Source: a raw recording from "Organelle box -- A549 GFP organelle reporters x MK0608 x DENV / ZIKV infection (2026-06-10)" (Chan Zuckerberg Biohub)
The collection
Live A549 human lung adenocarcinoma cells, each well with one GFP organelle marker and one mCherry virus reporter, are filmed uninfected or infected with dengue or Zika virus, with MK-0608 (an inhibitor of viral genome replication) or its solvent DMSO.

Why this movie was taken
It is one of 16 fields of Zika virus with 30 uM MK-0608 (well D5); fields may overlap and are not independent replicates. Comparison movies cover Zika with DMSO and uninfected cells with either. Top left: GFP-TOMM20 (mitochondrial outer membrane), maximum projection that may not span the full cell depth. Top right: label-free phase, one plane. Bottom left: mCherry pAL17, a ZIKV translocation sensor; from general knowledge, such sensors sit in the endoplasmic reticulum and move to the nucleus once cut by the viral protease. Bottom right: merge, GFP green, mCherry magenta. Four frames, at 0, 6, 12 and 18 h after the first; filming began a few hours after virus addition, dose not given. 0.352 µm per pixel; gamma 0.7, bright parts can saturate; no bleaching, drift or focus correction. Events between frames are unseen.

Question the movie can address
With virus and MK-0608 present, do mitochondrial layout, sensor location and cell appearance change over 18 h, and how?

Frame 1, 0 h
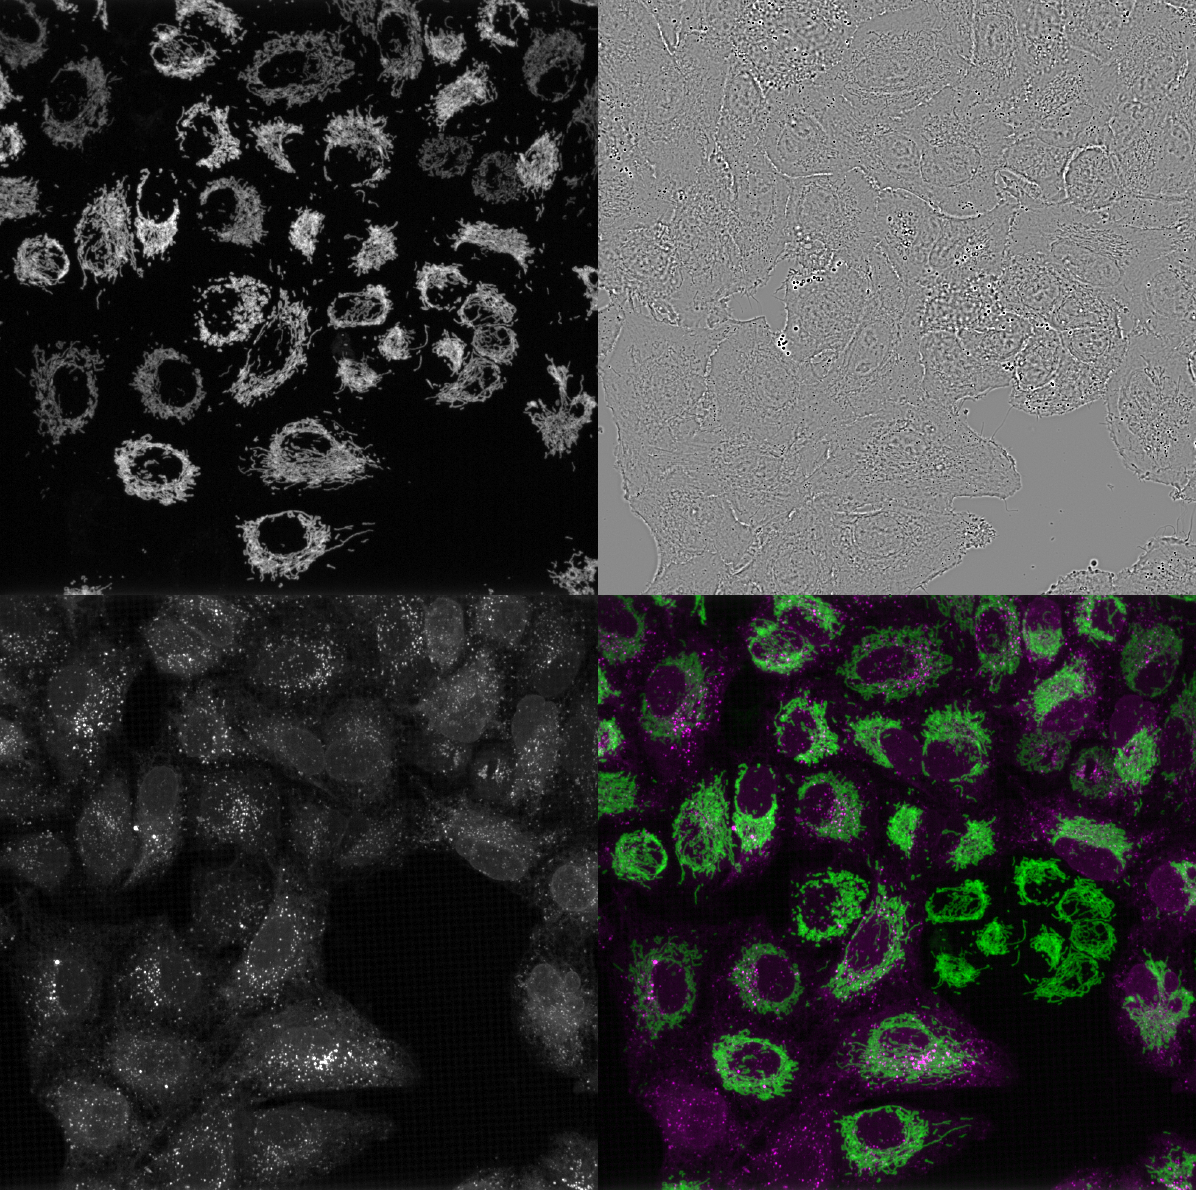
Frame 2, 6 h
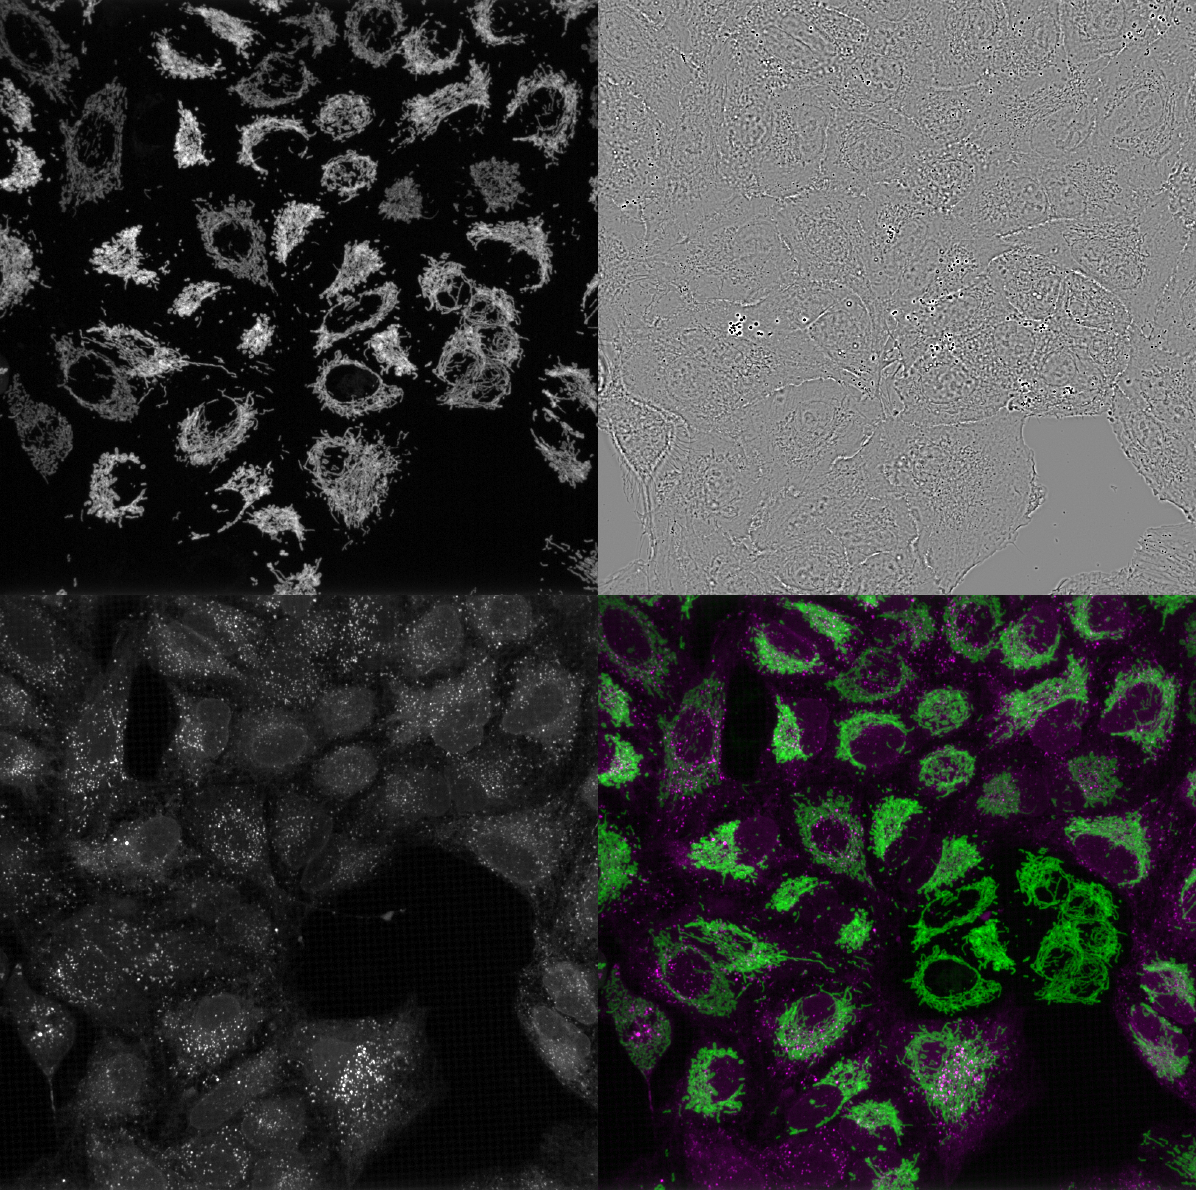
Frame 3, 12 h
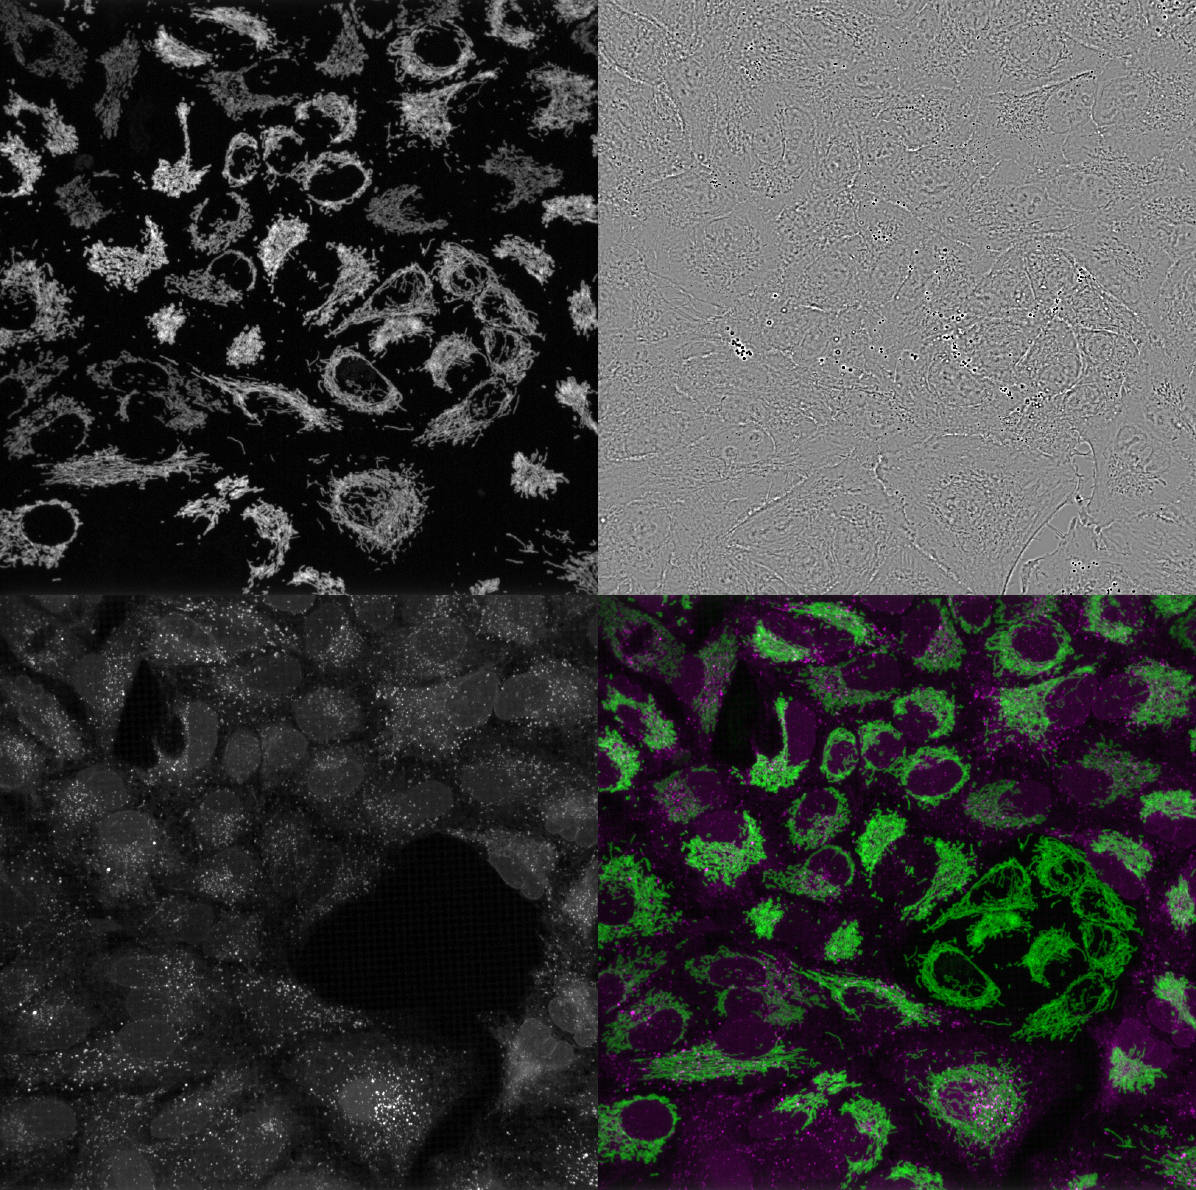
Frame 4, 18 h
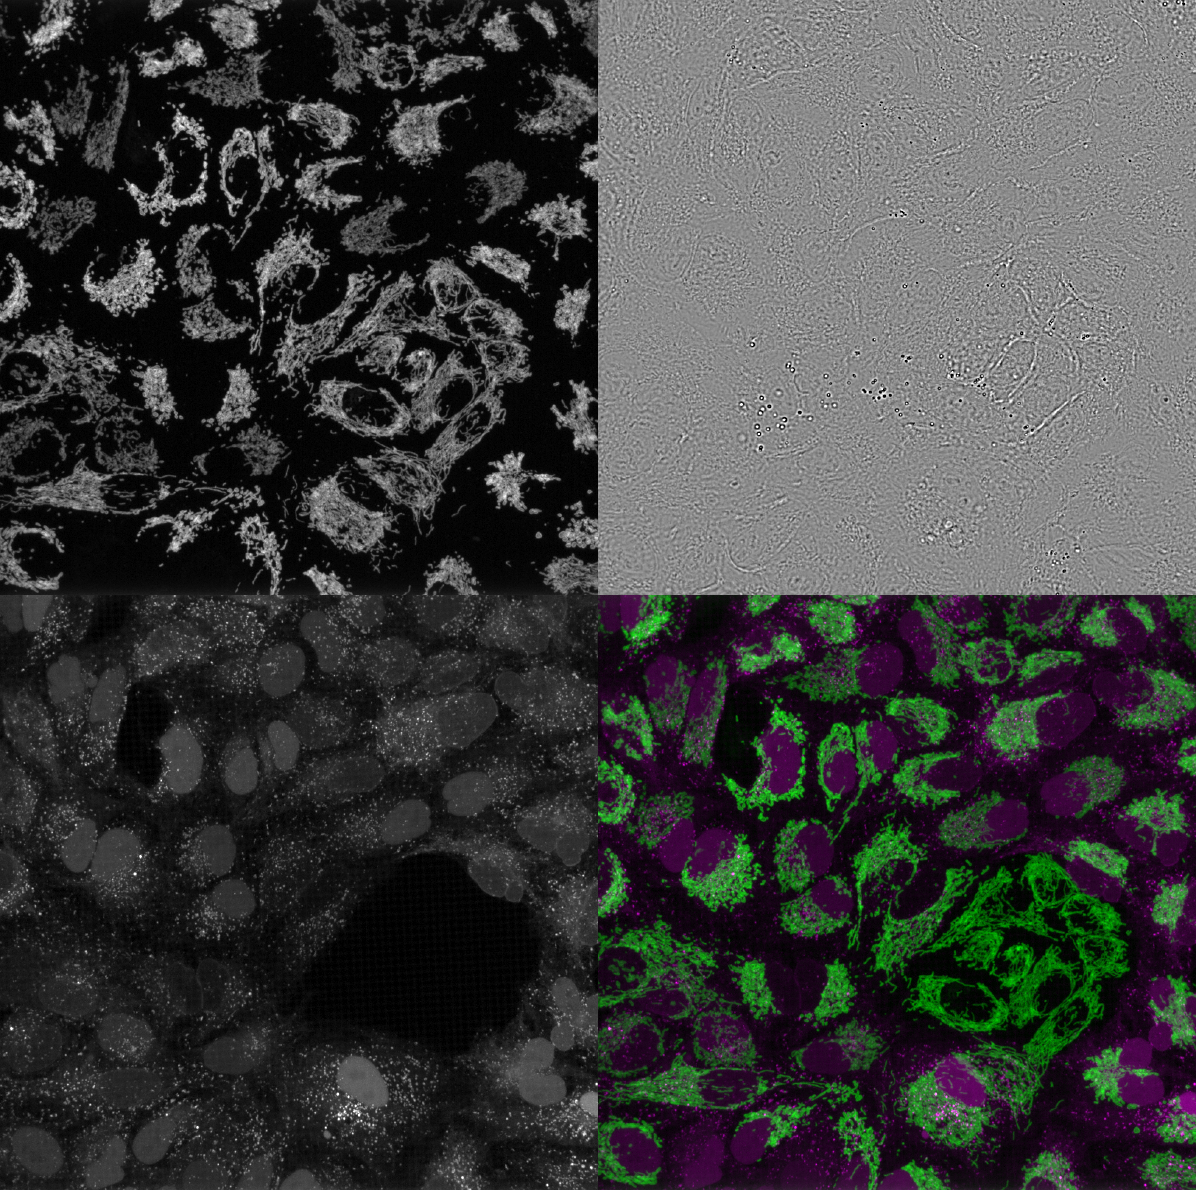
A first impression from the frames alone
Late, fairly concerted move of the protease sensor into nuclei despite MK-0608. The frames show few strongly nuclear cells through 12 h (about 4, 4, 2 in the notes), then about 15 at 18 h. Viral NS2B-NS3 cleavage is the expected cause. A polymerase inhibitor should prevent amplification, so the result suggests delay rather than abolition. Inferred routes are incomplete inhibition, drug decline or metabolism, a less sensitive viral subpopulation, or slow protease build-up from incoming RNA. The long plateau followed by a step looks more like renewed amplification crossing a cleavage threshold than linear translation of a fixed RNA input, but 6 h sampling cannot separate these.

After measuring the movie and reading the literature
Antiviral well: Zika sensor moves late, not never
In one well given a drug that blocks Zika genome copying, the fluorescent infection sensor still built up in most cell nuclei by 18 hours (22 of 27 nuclei in this field), up to about six hours later than in the one infected field without drug that was examined, and not in uninfected cells.

The sensor in these cells should sit in the endoplasmic reticulum and enter the nucleus once the Zika protease cuts it (record note; general knowledge). Replicate wells and a cleavage-resistant sensor do not exist in these data, so cause and mechanism below are inferred.

What is seen is a late build-up in nuclei. At 0 and 6 h few nuclei outshine their cytoplasm; at 18 h many are smooth bright ovals. Hand-picked nuclei give a median nucleus-to-cytoplasm ratio of 1.29, 1.19, 1.38 and 2.30, with 22 of 27 above 1.5 at 18 h. Of thirteen cells linked by eye from 12 to 18 h, twelve rise. An automatic count gives 0, 0, 1 and 15. The rise is less of a pure step than that count suggests: by 12 h the field is already slightly above uninfected drug-treated cells (p=0.001).

Uninfected cells do not do this. With the drug, 1 of 25 and 0 of 25 nuclei exceed 1.5 at 12 and 18 h; the automatic count in uninfected vehicle stays at zero. Drug, crowding and light are therefore poor explanations. A maximum projection would hide nuclear signal rather than create it; fine sensor texture falls more in infected fields, which I cannot explain, but GFP sharpness holds.

Repetition is uneven. D5_10 repeats the jump (2 to 14). D5_13 is weaker: 5 to 8, flat at some looser gates, 14 of 24 by hand. All three fields share one well.

The infected vehicle field jumps earlier: 2 of 30 nuclei at 6 h, 28 of 40 at 12 h, 30 of 36 at 18 h. The drug field at 18 h looks like vehicle at 12 h (p=0.35), is above vehicle at 6 h when itself at 12 h, and is below vehicle at 18 h in level (2.30 against 4.38) though not clearly in share of cells. The lag is thus up to about 6 h.

This narrows the first reader's account. A step is how untreated infection looks too, so it is no evidence for renewed amplification. Slowed replication suffices; fading drug, protease from incoming RNA, or a lower dose in this well remain open.

Partial block is plausible: in Vero cells most EC50 values are 6-20 uM, with 1.7 log10 RNA loss at 22 uM. Against it, 11 uM nearly abolished antigen there. The nearest opened paper used a dengue protease sensor with the related 2'-C-methyladenosine and saw a dose-dependent drop. What remains new is the hour-scale lag in living A549 cells, in one well. It is a useful warning that 'with MK-0608' here does not mean 'no viral protein'; as biology it is a new case of a known kind.

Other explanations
1. Lower virus dose, later infection or inactive drug in well D5, with no true drug effect on timing (about 15%). For: one well per condition, dose unstated, one vehicle field. Against: nothing in the movies; not excluded.
2. Drug potency falling with time, then fresh amplification (about 8%). For: a late rise. Against: not needed, as the vehicle field has the same step; cannot be tested at 6 h sampling.
3. Protease from translation of incoming RNA without replication (about 5%). For: the sensor needs only protease, and the small 12 h shift allows gradual build-up. Against: 12 of 13 linked cells rise in the last interval; a cleavage threshold could still mimic this.
4. Drug, crowding or light moving the sensor without virus (about 1%). Against: uninfected+drug 1/25 and 0/25 nuclei >1.5 at 12 and 18 h; uninfected vehicle 0/0/0/0 by automatic count.
5. Projection, focus, display or segmentation artefact (about 1%). The record says GFP is a maximum projection and does not say so for mCherry. Projection would put cytoplasm over nuclei and lower the ratio. A focal shift could raise it, and sensor fine texture does fall in infected fields (main 103 to 77, DMSO 258 to 158) more than in uninfected ones (102 to 101, 132 to 131). Against: GFP sharpness does not fall overall, uninfected nuclei do not brighten, and positive and negative cells lie side by side in one frame. Loss of puncta is unexplained.

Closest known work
Nearest: PMC5697845 (opened). A dengue-protease sensor that moves to the nucleus was used with 2'-C-methyladenosine, a close relative of MK-0608; the readout fell with dose at 24 h (MOI 5, drug after infection). Same: sensor class, drug class, less sensor output with drug. Differs: dengue, BHK-21, endpoint enzyme assay.
PMC4862633 (opened): MK-0608 (7DMA) against Zika in Vero: micromolar EC50, dose-dependent RNA loss, RNA production from 10-12 h, disease delayed in mice. Differs: no sensor, A549 or live imaging.
PMC9640912 (opened): ER-anchored flavivirus sensor; nuclear signal in dengue from about 8 h and growing; catalytically dead protease gives none; Zika protease cuts it. Differs: no polymerase inhibitor in the passages read.
PMC12057363, PMC7600424: search abstracts only.
Left as new: only the hour-scale lag of this readout in live A549 cells with Zika and MK-0608, in one well.

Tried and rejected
First detector without mitochondria and texture gates: outlined cell bodies and puncta, counts meaningless. Segmentation-free correlation of sensor with GFP: falls 0.57 to 0.33 in main but also 0.62 to 0.42 in uninfected vehicle as cells crowd; too weak alone. My earlier statements that fewer cells convert with drug and that all gates keep the step in every field were withdrawn after checks. Not measured by hand: D5_10, uninfected vehicle, vehicle-infected at 0 h. Searches on single-cell timing, protease without replication, a related reporter paper and cell-type dependence gave no direct match. Four listed movies were not opened (limit of five).

